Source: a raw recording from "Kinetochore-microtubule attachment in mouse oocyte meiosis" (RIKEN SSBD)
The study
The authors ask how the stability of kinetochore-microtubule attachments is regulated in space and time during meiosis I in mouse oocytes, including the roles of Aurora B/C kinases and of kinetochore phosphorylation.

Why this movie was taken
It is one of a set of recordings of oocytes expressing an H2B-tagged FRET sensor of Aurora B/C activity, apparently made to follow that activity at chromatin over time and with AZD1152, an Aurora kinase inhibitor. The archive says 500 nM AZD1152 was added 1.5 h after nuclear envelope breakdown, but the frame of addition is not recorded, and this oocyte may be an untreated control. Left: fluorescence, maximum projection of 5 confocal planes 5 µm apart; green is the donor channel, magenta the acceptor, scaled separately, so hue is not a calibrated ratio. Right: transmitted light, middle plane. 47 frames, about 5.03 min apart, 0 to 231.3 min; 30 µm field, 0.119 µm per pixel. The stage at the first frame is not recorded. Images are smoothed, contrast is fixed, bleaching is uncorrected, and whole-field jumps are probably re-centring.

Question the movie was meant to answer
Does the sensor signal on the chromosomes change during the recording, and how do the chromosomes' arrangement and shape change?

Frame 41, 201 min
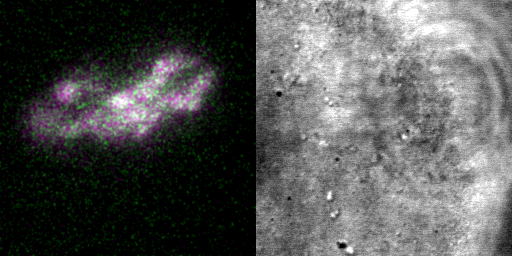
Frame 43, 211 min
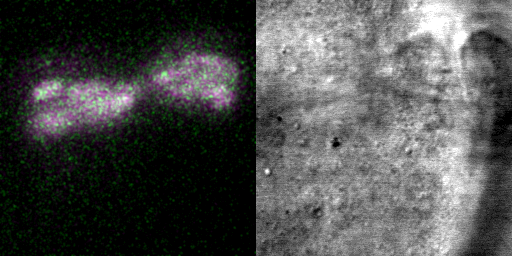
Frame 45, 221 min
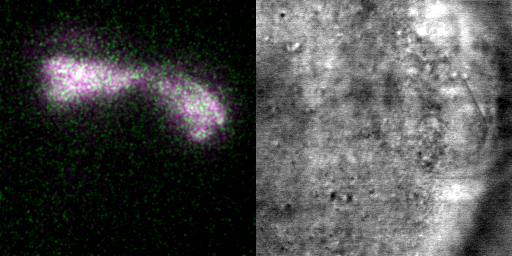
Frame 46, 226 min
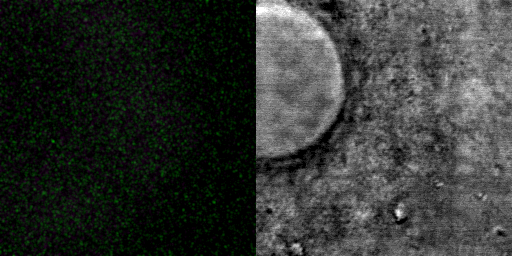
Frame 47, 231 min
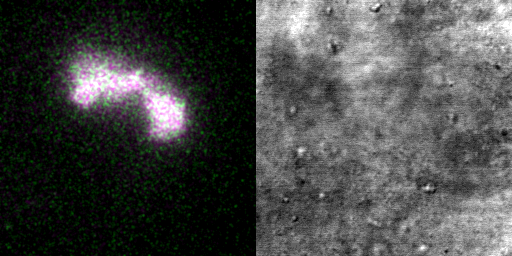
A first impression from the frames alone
Partial separation that never clears its bridge and then shortens. Seen: two masses stay joined by a strand from 211 to 221 min, with centres about 13-14 µm apart. At 231 min a thicker neck joins masses only about 8 µm apart. Inference: unresolved homologs may have pulled the halves back, or spindle force or cytokinesis failed. Aborted polar-body extrusion under Aurora B/C inhibition is reported in other work cited in the notes. Tilt into depth could also shorten the projection and brighten the neck, and the intervening frame has no usable chromatin.

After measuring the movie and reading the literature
Half-parted egg chromosomes appear to close up
In this mouse egg the chromosomes stretch into two joined lumps beside a bulge of the cell and 10 minutes later look closer together, which fits the published failure to finish this division without Aurora B/C activity, though a turn of the object in depth could look the same.

What cannot be settled comes first. These files are maximum projections, so a true 3D shortening in oocyte L19 is untested, and a simulated tilt of 45-50° reproduces its last frame within 10% on area, length, total and mean signal. Most simulated settings do not match, but most also fail to reproduce the untilted frame. An earlier hint that the object was too bright for tilt is withdrawn. The spindle is unlabelled and no untreated control is recognisable.

At the end of meiosis I a mouse oocyte separates its homologous chromosomes and pinches one set off in a small polar body. In L19 this starts and is not seen to finish. The chromosomes form no clean plate; they stretch into two masses joined by a strand, the outer one beneath a bulge of the cell surface. Mass centres are 13.8 µm apart at 211 and 216 min, 12.9 at 221 and 7.5 at 231 min. Length along the chromatin falls from 28.0 to 25.4 and then 19.3 µm, the neck thickens, and total signal hardly changes. The observation is therefore confirmed as a projected change. Its largest step is one frame after a field or focus jump, although shortening starts before that.

Across all four movies, projected elongation followed by shortening occurs in 3 of 4, and two joined masses that then close up in 2 of 4. L20 is the stronger case: the outer mass sits in a large protrusion, and the masses go from 14.8 to 8.5 µm apart while the protrusion is still in view. A field jump follows, and a bulge is still present at frame 42, so full resorption was not followed. L25 contracts from an 18.3 to a 10.4 µm length without ever splitting. L26 is the counter-case: its masses stay about 13-14 µm apart to the end.

The best explanation is abortive anaphase with failed cytokinesis under Aurora B/C inhibition, about 0.6 for L19 and 0.8 for L20. Drug treatment and cytokinesis failure are inferred. PMC3937256 reports that oocytes with Aurora B/C blocked extrude polar bodies and then retract them, and likens this to AZD1152 treatment. PMC6168559 reports that a protrusion recedes when the spindle collapses under Cdk1 inhibition. Recoil of unresolved homologs may contribute, but L25 shortens with no bridge.

The source paper's full text and figures could not be opened. What would be new is only the chromatin closing up through a bridge, in 2 of 4 movies and with mechanism untested. I rate the finding largely already known and of modest interest.

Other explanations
(1) Tilt into depth, with the field jump. Not excluded. First simulation: 55° gives length about 16-17 µm and mean mostly 0.34-0.40 against 17.3 µm and 0.436, but its zero-tilt controls often missed the real frame (area 84-245 against 148-154 µm²). Repeated with the zero-tilt total matched (27 settings of thickness, optics and plane offset): 25 of 27 settings failed to match at 45°, 50° and 55°, or matched at none, but those failures carry little weight because the zero-tilt controls still ranged over 99-230 µm². The setting that matched real frame 47 within 10% on area, length, total and mean at both 45° and 50° is also one whose zero-tilt image agrees with real frame 45 (151 against 148 µm², mean 0.35). So brightness does not argue against tilt. It needs about 9-10 µm of depth difference in 10 min. About 0.35 for the L19 step. (2) Bridge tension from unresolved homologs: possible; not required across the set because L25 shortens with no two masses. About 0.2. (3) Spindle collapse, after which the protrusion recedes, as reported with Cdk1 inhibition (PMC6168559): spindle unlabelled, about 0.4 as a component. (4) Normal late anaphase in L19: 0.05. (5) Phototoxicity or sensor overexpression: untestable without a control, about 0.1. Components overlap.

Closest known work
Nearest: PMC3937256 (opened, text only). Mouse oocytes with dominant-negative AURKC begin to extrude polar bodies, fail cytokinesis and retract them (about 95%; Fig 8A, Movie S4, H2B-mCherry, 20 min intervals), described as reminiscent of ZM447439 and AZD1152. Same: species, division, loss of Aurora B/C activity, protrusion then retraction. Different: a dominant negative; the passages read do not measure a bridge or the distance between masses. Left as new: at most a 5-min view of joined chromatin closing up, in 2 of 4 movies. PMC4534787 (opened): review; kinase-dead Aurora-C oocytes fail meiosis I cytokinesis and become polyploid, partly recapitulated by high-dose ZM447439 and AZD1152. PMC6168559 (opened): under Cdk1 inhibition, spindle collapse during protrusion makes it recede; different inhibitor. PMC2903667 and PMC2995614: tried, not in the open collection, not read.

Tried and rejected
Bending as the cause of the shorter chord: rejected, length along the body also falls. Chromatin leaving the field in L19: disfavoured, total stable and no border contact. Brightness as evidence against tilt: withdrawn after the repeat simulation. Following the cell edge across frame 46 by registration: failed. Complete resorption of the L20 protrusion: not claimed, since a bulge remains at frame 42 after a jump. A check under-segments early frames because its threshold adapts; those values were not used. L20 chromatin touches the field border at frames 36-40 at one or both thresholds, so those lengths and distances may be cut short; L26 frame 44 omits the faint outer part. The protrusion size in L20 was judged by eye, not segmented. The projection could produce the L19 step, and the absence of a bulge at frame 47 could come from the field jump.

